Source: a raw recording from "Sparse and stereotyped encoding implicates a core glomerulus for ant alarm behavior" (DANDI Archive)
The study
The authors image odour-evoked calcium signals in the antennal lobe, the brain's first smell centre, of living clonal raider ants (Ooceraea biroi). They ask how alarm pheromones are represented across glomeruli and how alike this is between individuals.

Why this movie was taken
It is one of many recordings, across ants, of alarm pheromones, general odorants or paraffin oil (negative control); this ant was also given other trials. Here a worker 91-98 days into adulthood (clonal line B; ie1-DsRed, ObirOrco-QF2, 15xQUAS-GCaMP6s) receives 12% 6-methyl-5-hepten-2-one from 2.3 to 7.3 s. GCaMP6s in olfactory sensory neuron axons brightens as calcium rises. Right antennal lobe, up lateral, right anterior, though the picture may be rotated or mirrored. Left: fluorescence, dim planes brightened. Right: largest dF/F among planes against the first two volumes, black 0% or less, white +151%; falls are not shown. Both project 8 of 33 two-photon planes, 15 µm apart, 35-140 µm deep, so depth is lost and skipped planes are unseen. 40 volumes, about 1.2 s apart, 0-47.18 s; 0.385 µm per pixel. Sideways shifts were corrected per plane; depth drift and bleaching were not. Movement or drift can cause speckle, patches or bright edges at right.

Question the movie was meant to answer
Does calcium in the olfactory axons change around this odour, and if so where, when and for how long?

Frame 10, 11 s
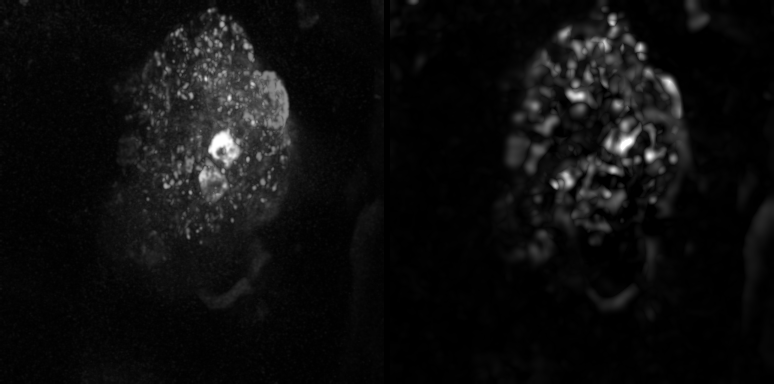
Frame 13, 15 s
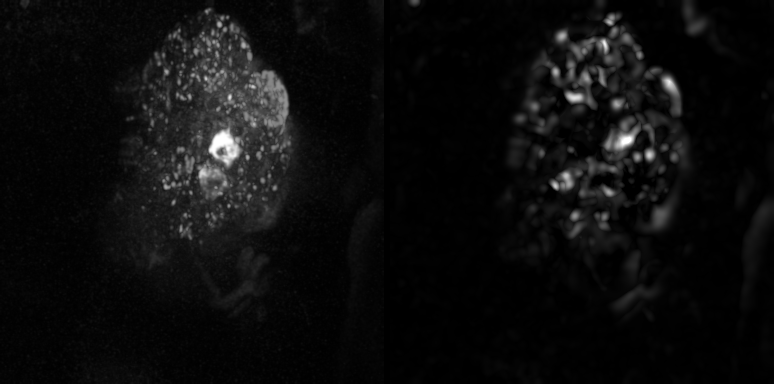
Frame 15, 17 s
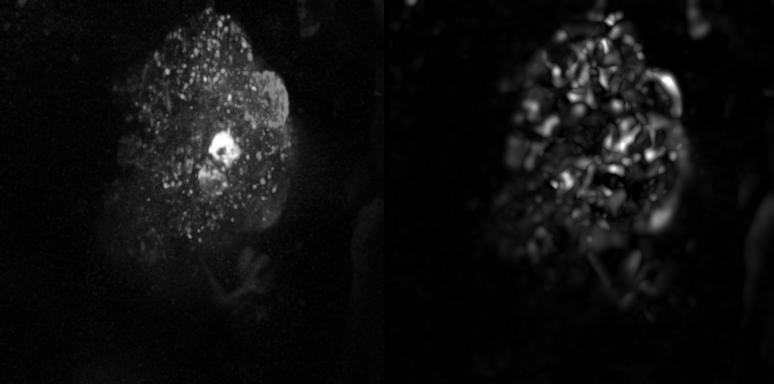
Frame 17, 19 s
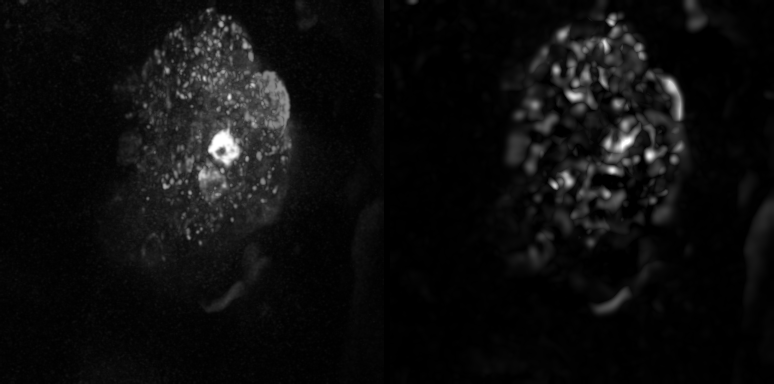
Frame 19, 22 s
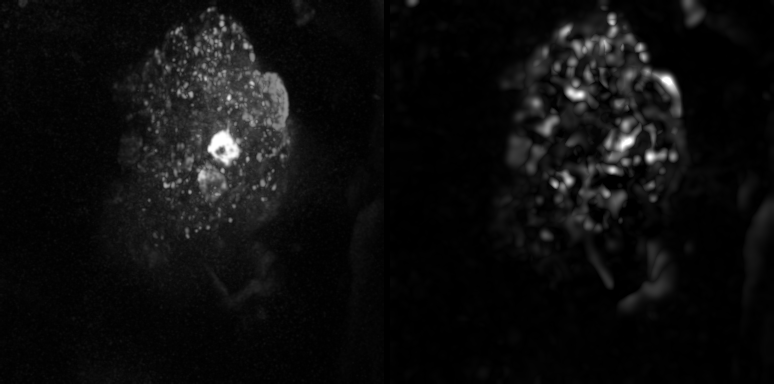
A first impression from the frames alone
One glomerulus brightens only after the odour ends and stays bright for over 30 s. Seen: the upper bright glomerulus hardly changes during the odour, brightens as a whole from about 10 s, levels off near 20 s and is still raised at 47 s. It stays bright through fast switches in position. At 35 s, when almost all other dF/F collapses because the lobe is near its baseline position, it is still about a quarter brighter than at rest and keeps a faint dF/F patch. The earlier notes record the same timing in this ant's two other ketone trials. Established: insect sensory axons can show different activity after an odour than during it. Inference: calcium in these axons may rise at odour offset, through release from presynaptic inhibition, lingering ketone, or slow recruitment of the receptor. A response to the imaging light or heat, which would also be locked to the start of each recording, is a real rival. Whatever its cause, a change this late and long would be missed by an analysis limited to the odour window.

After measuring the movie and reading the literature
Slow, lasting brightening of one smell-centre glomerulus
In all three recordings opened from one ant, a single cluster of smell-nerve endings brightens and stays raised for half a minute or more; where the start can be timed (two of three) it is about 8 seconds in, close to when odour responses begin on this equipment, so it is not good evidence of a signal that the odour has ended, and no odour-free recording was available to show that the odour causes it.

What is missing comes first. No paraffin-oil, no-odour or shifted-onset recording was available, so whether the odour causes this change is untested.

The change itself is real. In 3 of 3 ketone trials opened from this ant, the upper bright glomerulus brightens as a unit while the rest of the lobe does not. In the main movie it is steady for about 8 s, reaches about 1.5 times its start by 20-23 s and is 1.27 at 47 s. The lobe jumps in position, but comparing each late frame with its best-matched early frame still gives 1.44 at 17-33 s, with the rest of the lobe at 0.93. The 3% trial is cleanest: flat to 8.5 s, 1.19 at 9.7 s, about 1.4 afterwards, with the lobe steady during the rise. The second 12% trial is weaker evidence: its onset cannot be fixed and its late value falls near baseline when the lobe moves. Projection of only 8 of 33 planes could create such a rise through depth drift, and in one other ant a similar rise does track drift; matched frames and the steady 3% trial make that unlikely here.

The offset interpretation is not supported. It rests on nominal valve times. In the one movie with large, unmistakable responses (hexanol, another ant), these begin at about 7 s and peak near 10 s. The laboratory's later paper, with the same delay and stimulus length, treats frames 1-5 as before responses and frames 9-14 as the peak. Onsets here of 7.8 and 8.2 s, in 2 of 2 timeable trials, are close to that. The caveat is that arrival delay in this ant was not measured: it is inferred from one movie and a Methods section. One apparent response at 4.8 s in another ketone movie looks like movement. Nor would standard analysis miss this rise, since that paper integrates frames 6-40.

What remains is duration. The hexanol responses return to baseline by about 40 s; this rise is still clear at 47 s in 2 of 3 trials. No other ant gave a secure match (0 of 3). Long responses are known in fly receptors and fly sensory axons, and shorter ones in carpenter-ant antennal lobes.

The main rival is the recording schedule. A response to light from the first volume fits poorly in two trials (3.3 and 4.8 times worse), but an air-valve response is not excluded, and equal size at 3% and 12% does not help the odour reading. The source paper could not be opened. Verdict: real and repeatable within one ant, timing probably ordinary, cause and mechanism untested.

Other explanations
1. Locked to the recording schedule (light, heat or air-valve switch), about 20%. For: same timing in 2 of 2 timeable trials; no dose effect; starting upper/lower ratio similar each time (1.45, 1.56, 1.58); no control. Against: onset at 0 s fits 3.3 and 4.8 times worse (but only 1.5 times in the third trial), so light would need an 8 s lag. The valve is not excluded. The later paper says ants were first checked with paraffin oil for constant baseline, but those are other ants.
2. True odour-offset response, about 12%. For: the rise follows the nominal end in the 3% trial (interval 7.4-8.8 s); off responses are common in fly sensory axons. Against: plain responses on this rig start at 7.0 s in the one clear movie; no dip precedes the rise (0.98-1.04). If the ketone reached this ant without delay, this rival would regain strength.
3. Depth drift or focus, about 8%. For: the lobe jumps, only 8 of 33 planes are shown, and in another ant (rec_15992100) a similar slow rise does track drift. Against: position-matched frames, random discs, steady lobe during the 3% rise.
4. Another slow change in the axons (spontaneous or arousal state), about 5%: untested.
The lower glomerulus's fall (0.73-0.80 late in the main movie) exaggerates the contrast but does not cause the absolute rise. Saturation or fixed display contrast cannot create it.

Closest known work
Nearest opened: PMC11265976. Same species, sensor and 5 s stimulus; reports glomerular time courses and, for 3-hexanone in PGb, a slower decline in old ants. Left as new: a ketone-trial rise in one glomerulus still present about 40 s after the nominal odour end, in one ant.
PMC4735300 (opened): fly Or42b neurons fire for minutes after a 0.5 s pulse of certain odorants. Same: response far outlasts the stimulus. Differs: spikes, fly, other odorants, immediate onset.
PMC5960692 (opened): fly sensory axons show on, off and prolonged calcium responses (medians 25, 44, 27%). Same: axonal calcium. Differs: positive responses reached baseline within the 20 s recording in most or all examples described.
PMC2841603 (opened): Camponotus fellah projection neurons, slow returns of seconds and some prolonged tonic responses. Differs: second-order cells, shorter.
PMC9941220 (abstract only): alarm pheromone of this species.

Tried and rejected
Rejected as cause: saturation (unsaturated pixels rise), sideways shift (residual at most 1.1 px), position switching (matched frames), whole-lobe brightening (random discs).
Tested after writing: does any odour response start earlier than 7 s? A region in rec_15992100 rises at frame 5 (4.8 s) within the nominal odour window, which would speak against a rig delay; its value flickers between volumes, its surroundings change at the same time (similarity 0.79 falling to 0.54) and bright fibres enter and leave the picture, so I attribute it to movement, though an early response there is not strictly excluded. The grid scan for earliest rises was too movement-prone to time arrival in the ketone movies.
Withdrawn: the slow rise in rec_15992100 as support.
Not used: the main movie's right panel, already high from frame 3 through movement. The lower glomerulus showed no consistent step at the same time. Searches on laser-evoked activity and on this ketone's prolonged responses found nothing direct.

